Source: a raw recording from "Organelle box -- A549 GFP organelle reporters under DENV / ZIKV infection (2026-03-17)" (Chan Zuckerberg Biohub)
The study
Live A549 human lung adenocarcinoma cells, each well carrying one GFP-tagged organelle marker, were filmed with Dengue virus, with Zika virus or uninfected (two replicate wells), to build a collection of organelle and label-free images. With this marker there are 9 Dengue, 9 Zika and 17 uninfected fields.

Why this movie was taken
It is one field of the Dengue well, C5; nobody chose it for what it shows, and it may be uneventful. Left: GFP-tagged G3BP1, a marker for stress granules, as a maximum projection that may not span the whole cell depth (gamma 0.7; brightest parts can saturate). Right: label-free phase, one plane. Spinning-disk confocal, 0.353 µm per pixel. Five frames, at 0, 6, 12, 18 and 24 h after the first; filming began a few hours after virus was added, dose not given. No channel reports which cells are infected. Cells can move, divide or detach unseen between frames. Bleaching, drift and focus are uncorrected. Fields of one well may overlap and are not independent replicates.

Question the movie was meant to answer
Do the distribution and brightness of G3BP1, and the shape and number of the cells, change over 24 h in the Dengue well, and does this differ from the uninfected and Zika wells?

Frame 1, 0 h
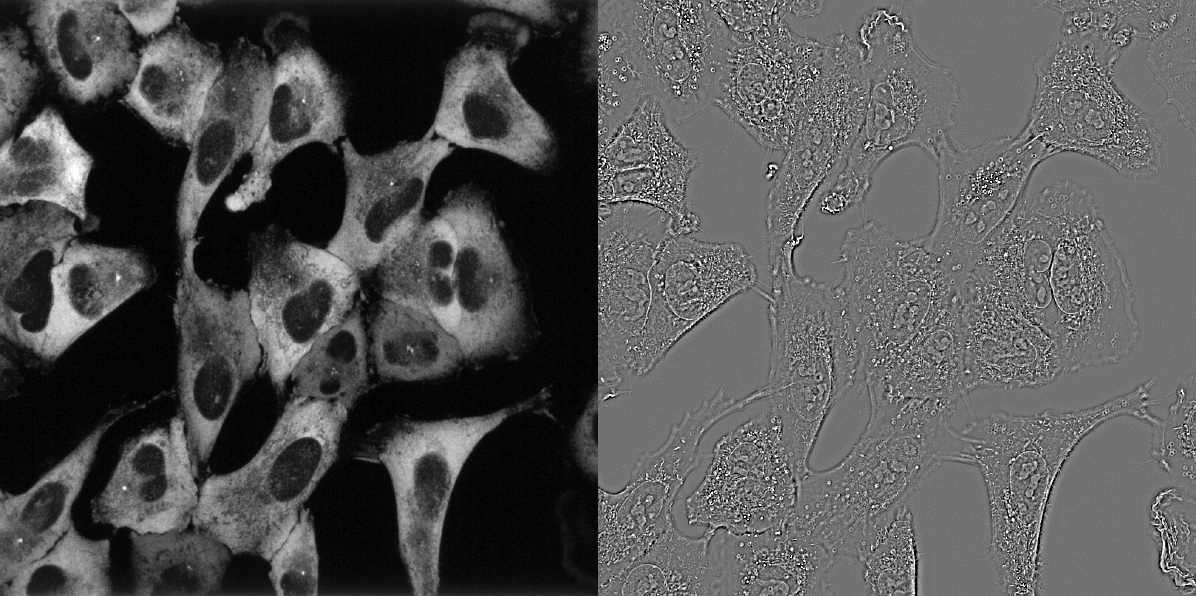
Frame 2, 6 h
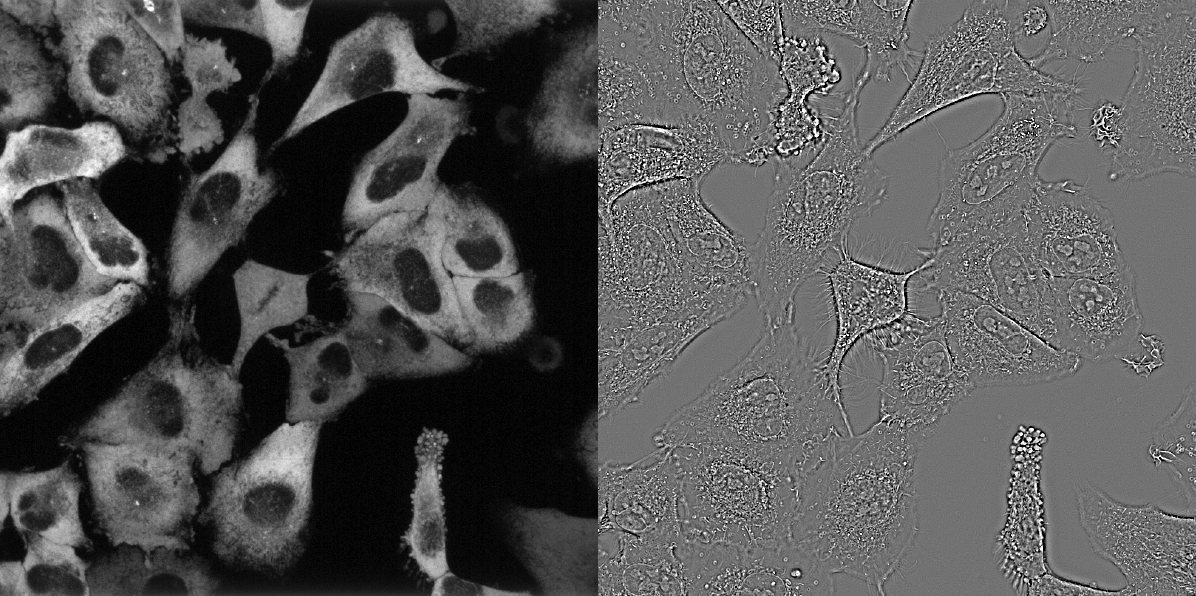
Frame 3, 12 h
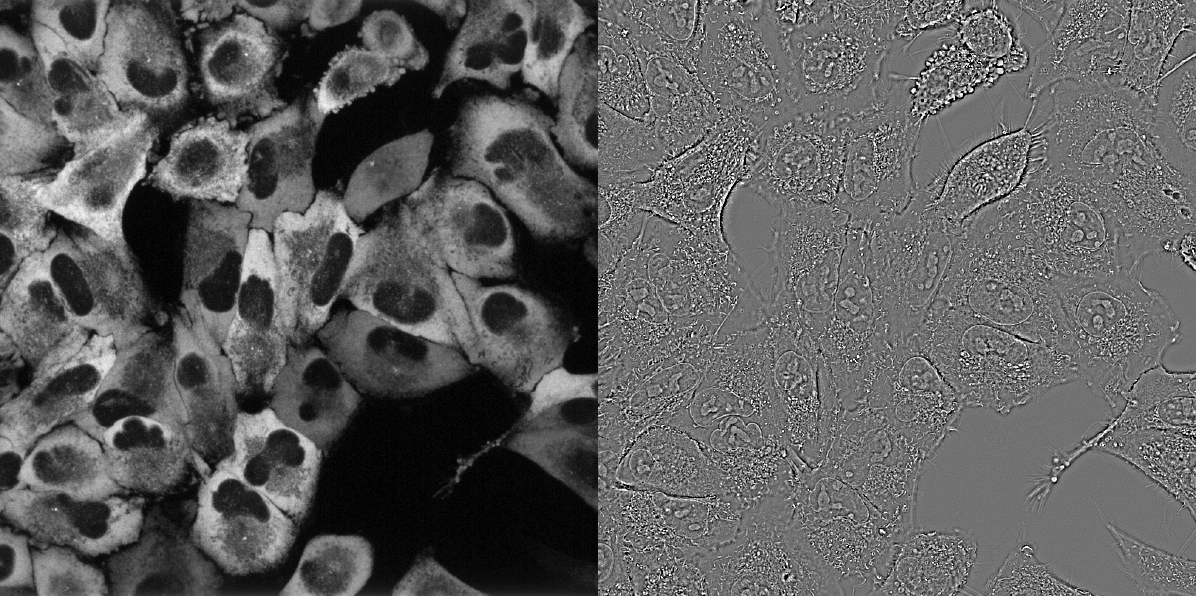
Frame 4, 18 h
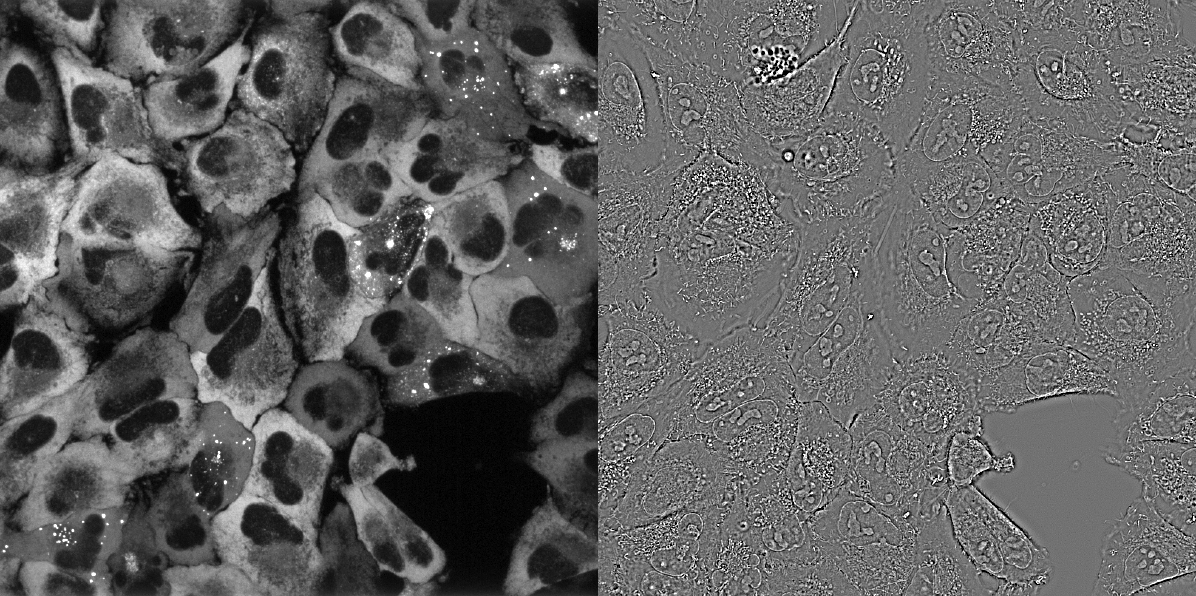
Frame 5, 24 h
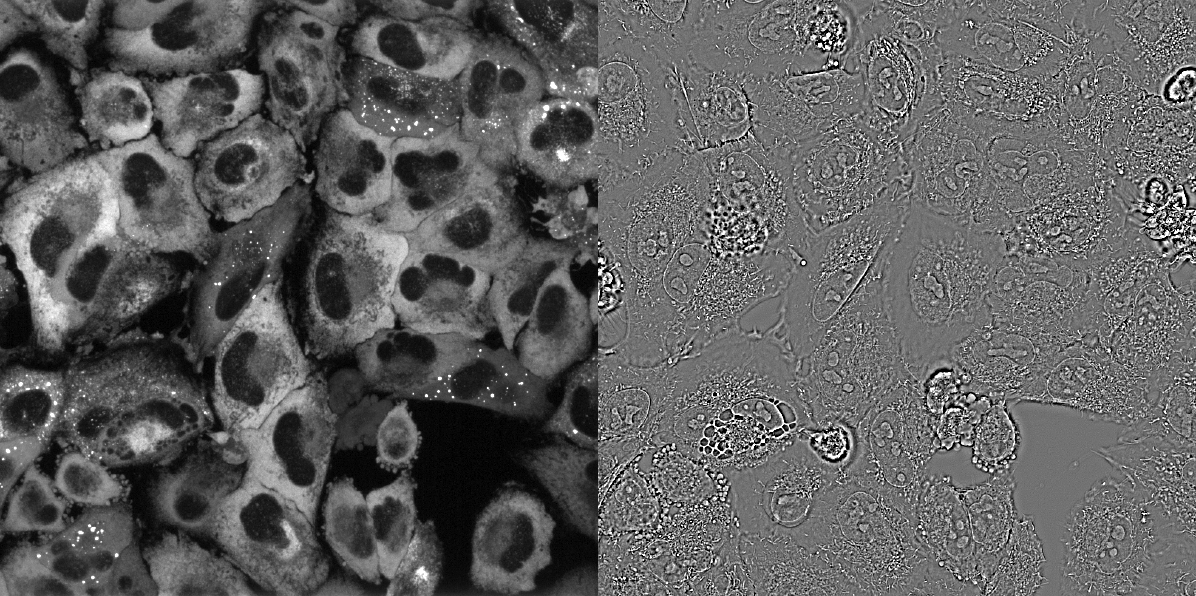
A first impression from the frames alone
Vacuoles ring a G3BP1-rich perinuclear mass, and a nearby unvacuolated cell may show an earlier stage. Seen: round vacuoles, clear in phase and excluding G3BP1, surround a bright mass next to the displaced nucleus, while many puncta fill the rest of the same cell. A cell just above has a coarse bright perinuclear patch without obvious vacuoles. At 18 h juxtanuclear zones were mostly poor in G3BP1, so some cells may switch from excluding it there to enriching it. Inference: candidates are virus-induced ER or endolysosomal swelling, a paraptosis-like death, G3BP1 trapped with RNA at a perinuclear compartment, or cytosol simply squeezed and thickened between vacuoles. Similarly vacuolated cells were noted in another Dengue field and a Zika field but not in three uninfected fields, a small comparison.

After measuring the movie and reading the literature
Dengue-well cells gather stress-granule protein beside the nucleus
At 18 and 24 h in one Dengue well, 16 of 43 bright spots checked were lumps of the stress-granule protein G3BP1 beside the nucleus, against 0 of 23 in uninfected fields (only 8 of those from the same times); one lump is ringed by clear bubbles, but what causes either is untested.

What could not be tested comes first. No channel shows virus, ER, lysosomes or free cytosol, and all calls are used, so the nature and cause of the mass and the vacuoles are inference.

Seen: at 24 h clear round bodies, dark in GFP and rimmed in phase, surround a G3BP1-rich mass beside an indented nucleus. The mass is 2.9 times the cytosol of the same outline and not saturated. The unvacuolated cell above has a coarse bright patch. Two nuclei lie in the vacuolated outline, so its puncta may belong to an overlapping neighbour.

Wider count: unlabelled crops of automatic candidates gave compact masses in 16 of 43 Dengue, 2 of 14 Zika and 0 of 23 uninfected candidates; only 8 uninfected ones were time-matched. Dengue is three fields of one well. The detectors alone separated the conditions poorly, so the contrast depends on my scoring. Infected frames before 18 h were not scored, so onset is unknown.

Link to vacuoles: at least two DENV_7 masses show no clear vacuoles, and three of about six vacuolated cells have no bright mass. Each can occur alone; association is neither shown nor excluded. In the one likely predecessor, judged by position, the zone reads 0.23, 0.38 and 0.53 at 12, 18 and 24 h, but at 18 h it is no brighter than one cytosol sample. The reader's order is possible in one cell, not a rule.

Could the processing produce it? A maximum projection can overlay cells or depths, so puncta and mass may be superposed, but it does not sum thickness. Image reduction may blur packed granules into a lump, and saturation hides texture in the two brightest DENV_4 masses. None explains the phase vacuoles or the unsaturated main mass. Local crowding of cytosol remains possible: one DENV_7 cell is bright between its vacuoles.

Best reading: infection-associated gathering of G3BP1 beside the nucleus, perhaps at virus-remodelled ER. The nearest opened paper shows G3BP1 colocalising with dsRNA in Zika-infected cells (PMC6613768). Against that site, nine of ten scored Dengue masses are below 50 µm2, while published Zika compartments are 50-300 µm2 (PMC10754076). Gathered stress granules and aggresomes are live rivals. Vacuolation is already known for Zika.

The record reports none of this. What remains new is the compact juxtanuclear form in live Dengue-well cells, and its meeting with vacuoles in one clear cell: a new case of a known kind. Deciding needs dsRNA, NS3, ER, LAMP1, Golgi and p62 staining with a cytosolic reporter, more wells and imaging every few minutes.

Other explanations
1. Cytosol thickened or squeezed: 0.15. Against: at least two masses lack clear vacuoles; a maximum projection does not sum depth; uninfected mitotic cells read 0.10-0.20 against flat areas 0.08-0.15 (four and three usable hand-placed boxes, cells differ in expression). For: a vacuolated DENV_7 cell is bright (0.53) between its vacuoles at (123,251), away from any juxtanuclear mass. A cytosolic reporter is the missing test.
2. Stress granules gathered or merged beside the nucleus: 0.3. For: clusters of separate puncta in 8 of 14 Zika and 5 of 43 Dengue candidates; many masses are coarse; image reduction could blur packed granules into a lump. Against: four unsaturated crops look smooth by eye (26, 30, 36, 52). Two of the brightest DENV_4 masses are saturated, so their texture cannot be judged.
3. Aggresome, autophagic aggregate or dying-cell condensate: 0.2; untested. Many mass cells are flat and attached.
4. Vacuoles as swollen ER/paraptosis-like (0.5) or endolysosomal (0.35); untested; neither explains the mass.
5. Display or optical artefact for the main mass: below 0.03. Well position, density or handling could separate the wells and is not excluded.

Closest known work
Nearest: PMC6613768 (passages opened): Zika; G3BP1 diffuse in mock cells, strongly colocalised with dsRNA in infected cells, present with replication complexes. Same protein, related virus. Left as new: live Dengue-well cells, a compact juxtanuclear shape, and its coincidence with vacuoles in one clear cell. It cites TIA-1 at perinuclear tick-borne encephalitis replication sites.
PMC4081823 (passages opened): Dengue-2, HuH-7; G3BP1 colocalises with viral RNA in punctate patterns; no large juxtanuclear mass in passages read.
PMC10754076 (passages opened): Zika gathers ER and dsRNA in 50-300 µm2 perinuclear compartments; G3BP1 not mentioned in passages returned; most masses here are smaller.
PMC10830107 (passages opened): G3BP1 condensation of West Nile, Zika and SARS-CoV-2 RNA; G3BP1 excluded from the SARS-CoV-2 replication organelle.
PMC7508361 and PMC9555206 (passages opened): Zika paraptosis-like vacuolation, citing Monel 2017 (PMC5470047, not available); G3BP1 not examined in passages read.
PMC12282152 (abstract only): an arterivirus recruits G3BP1 to replication sites.

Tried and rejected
Results against the reading: three detectors did not separate infected from uninfected fields cleanly; in a check U1_5 scored 27 at 24 h against Dengue 16-25. The stricter 16-direction detector gave, at 24 h, Dengue 7, 5, 14, Zika 8, uninfected 4, 1, and at a looser threshold Dengue 17, 13, 23, Zika 12, uninfected 15, 9. The separation therefore rests on scoring by eye, by one scorer who had already seen the fields. Only 8 of 23 uninfected candidates are time-matched. At the strict threshold the detector missed the vacuole-ringed mass itself (found at the looser one, (141,441)), so it is not among the 16. The 18 h predecessor patch (0.38) is no brighter than one cytosol sample (0.40). Most masses are smaller than published replication compartments. DENV_4 (322,193), cited in my first draft as vacuole-free, has small round bodies beside it in phase, so it was withdrawn. 'Masses usually lack vacuoles' was also withdrawn, since vacuoles were not scored in the 18 masses. No per-cell rates. All calls were used, so no further test could be run.

